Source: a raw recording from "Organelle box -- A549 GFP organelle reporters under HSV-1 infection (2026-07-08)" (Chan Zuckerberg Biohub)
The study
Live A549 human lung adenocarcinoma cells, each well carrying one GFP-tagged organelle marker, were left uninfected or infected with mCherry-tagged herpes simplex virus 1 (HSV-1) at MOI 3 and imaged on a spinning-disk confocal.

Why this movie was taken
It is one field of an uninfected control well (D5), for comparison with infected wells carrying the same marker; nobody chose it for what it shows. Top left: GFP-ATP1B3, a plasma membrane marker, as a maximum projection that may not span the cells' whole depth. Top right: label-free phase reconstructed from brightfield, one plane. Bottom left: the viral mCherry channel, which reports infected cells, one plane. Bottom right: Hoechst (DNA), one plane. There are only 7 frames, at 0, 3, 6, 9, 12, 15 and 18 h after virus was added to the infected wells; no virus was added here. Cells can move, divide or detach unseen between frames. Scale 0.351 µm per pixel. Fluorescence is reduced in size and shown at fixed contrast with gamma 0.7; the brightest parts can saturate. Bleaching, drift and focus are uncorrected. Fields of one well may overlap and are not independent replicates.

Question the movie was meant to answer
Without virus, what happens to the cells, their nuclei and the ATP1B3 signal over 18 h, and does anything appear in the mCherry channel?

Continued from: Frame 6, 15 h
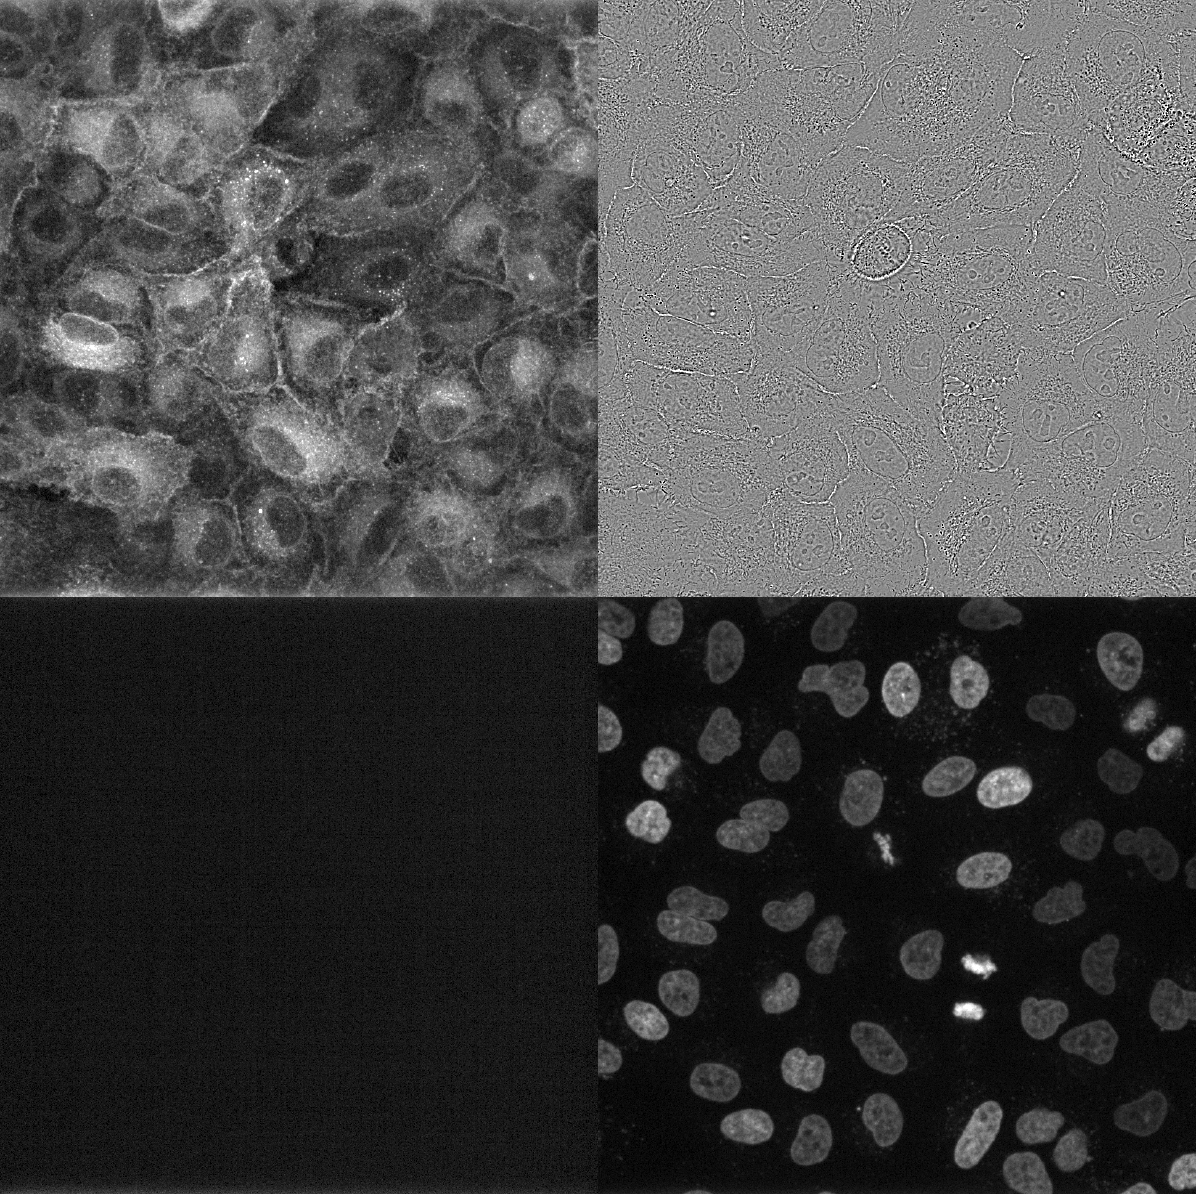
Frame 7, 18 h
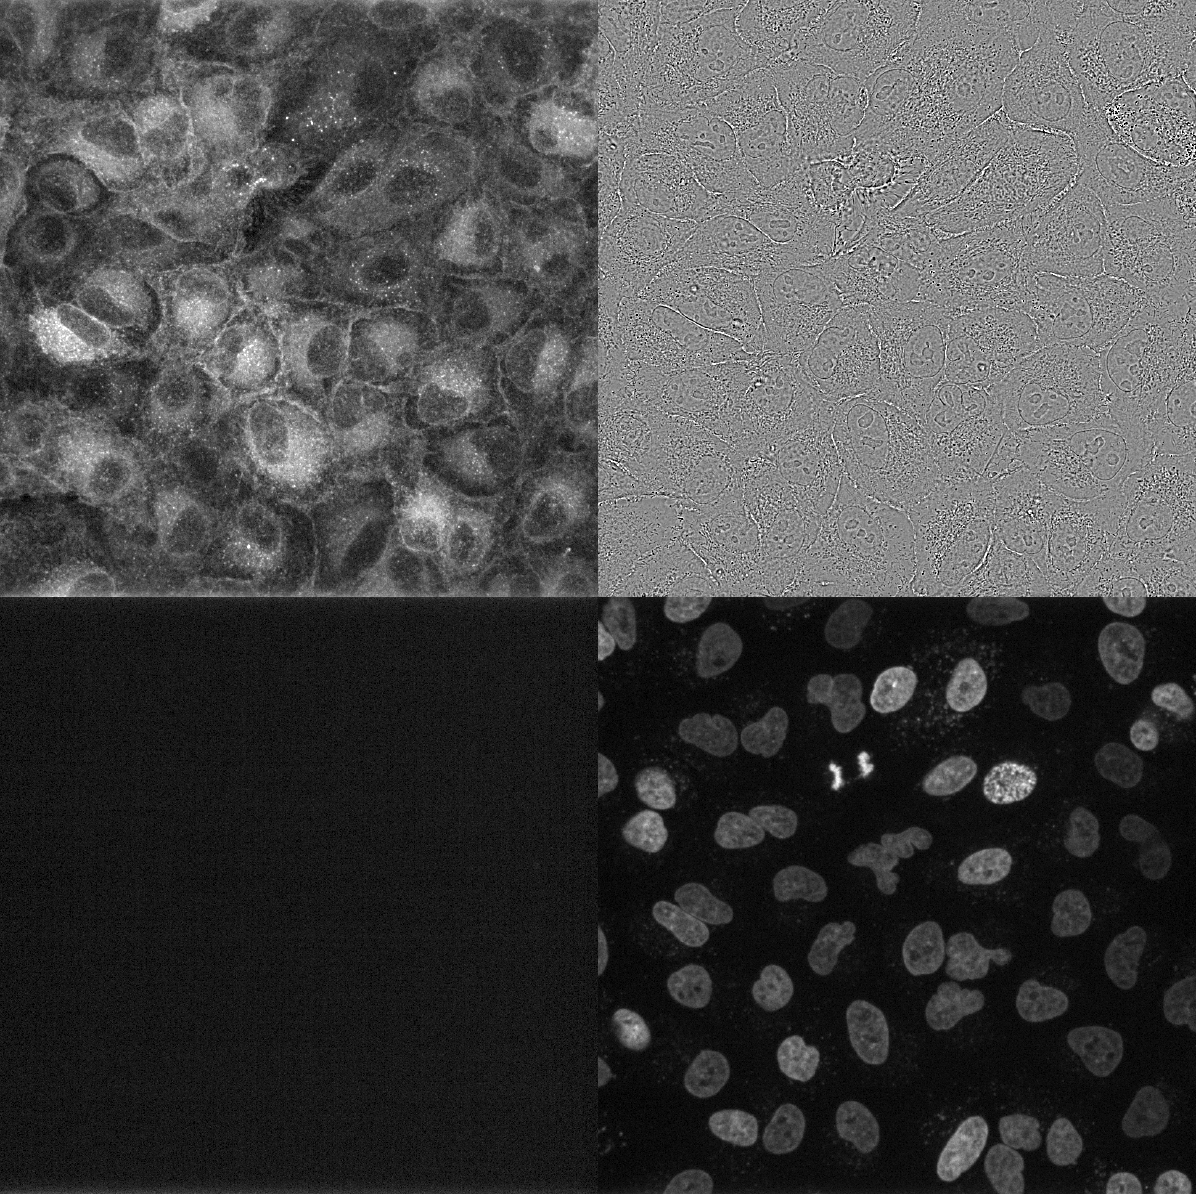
The uninfected cells are still cycling at 18 h, so the full series covers a healthy, proliferating sheet. The cell that had gained perinuclear ATP1B3 puncta by 15 h has gone from interphase to two separated chromosome masses, fitting anaphase. Its body has contracted, opening a gap crossed by fine retraction fibres; the bright puncta stay inside it, probably vesicles to be shared between daughters.

The cell in probable metaphase has flattened and its gap has closed, but its chromatin now forms one connected, strongly lobed mass about 28 µm across. This could be two touching daughter nuclei or one nucleus left by a failed division; no clear ATP1B3 border decides. The central telophase pair did separate, into two lobed, decondensed nuclei, one with a bud on a narrow neck. Uneven envelope reassembly or imperfect segregation could cause such shapes. A sharp ATP1B3 line again separates the upper daughter from the old neighbour, so their contact was restored after mitosis.

The right-edge pair has slightly larger, rounder nuclei, fitting G1, while one nucleus right of the anaphase cell has turned granular, probably prophase. The bright left-side sister keeps its perinuclear rim. mCherry remains at background throughout, as expected without virus.

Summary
These uninfected A549 cells spread, migrated and divided until they filled the field. At 0 h they formed an incomplete sheet covering nearly nine-tenths of it, with ATP1B3, a Na⁺/K⁺-ATPase β subunit, at contacts, ruffled edges and perinuclear puncta. Edge cells moved into open ground by 3–9 h, and the last left gap closed by 15 h. Division supplied more cells: two presumed daughter pairs and two early mitotic cells appeared at 6 h, two anaphase or telophase pairs at 9 h, at least five new daughter pairs at 12 h, and further mitoses at 15 and 18 h. Nuclei in the field rose from roughly 40 to 60, although some cells may have migrated in, so each cell had about a quarter less ground. Mitotic cells contracted or rounded, kept retraction fibres on the substrate, and mostly respread. ATP1B3 contacts were remodelled as this happened: one sharp central contact was clear from 6 to 12 h, weakened at 15 h as the cell beside it divided, and was sharp again at 18 h against one daughter.

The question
The movie answers clearly for this field that uninfected cells keep cycling (6–18 h), most nuclei stay in interphase with visible nucleoli, and no mCherry signal rises above background in any frame. The channel can report virus: in one infected field, mCherry-filled cells are obvious by 9 h. No obvious wave of death or detachment appears, though single losses between frames could be missed. It answers only partly for ATP1B3. The marker stays at cell borders throughout. Bright lines are fewer per cell area from 9 h, but the ratio of perinuclear to more distant signal is similar at 0 and 18 h (1.21 and 1.26), so no general move inward is shown. Median signal over cells falls by about a fifth, here and in a second field of this well; bleaching, dilution by division or less pump could explain it. Rounding, retraction fibres, gaps and lobed nuclei all occur without virus, so none alone would indicate infection. Two fields of one well cannot give the well-to-well range.

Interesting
1. A large upper cell appears to hold two bright nuclei from 0 to 18 h without dividing. It may be an arrested product of failed cytokinesis. Hoechst puncta lie around the nuclei; most of the field's distinct puncta are there at 0 h, but puncta then rise about fivefold across the field, and in the second field too. That favours dye gathering in lysosomes or mitochondrial DNA over fragments from this one cell. Moderately confident that it is binucleate. Test with a membrane stain in 3D, p21 and EdU, and lysosome and mitochondrial markers.

2. Strongly lobed chromatin follows two mitoses between 15 and 18 h: one gives two lobed nuclei, one of them budded; the other gives a single connected mass and may have failed to divide. They could reflect uneven envelope reassembly, missegregation, or stress from Hoechst and light; strong illumination disturbs mitosis in other human cells (PMC10620154). The lobing is clear, the cause uncertain. Test with minute-scale imaging of H2B and lamin, with and without Hoechst and at lower light doses.

3. A few cells become much brighter in ATP1B3 than their neighbours by 15–18 h; one left-side sister goes from about 1.2 to 1.8 times the other within 3 h. Unequal inheritance, ER retention or a thicker body could do this. The difference is clear, the cause unknown. Test with full-depth stacks, an ER marker and surface labelling of ATP1B3 through division.

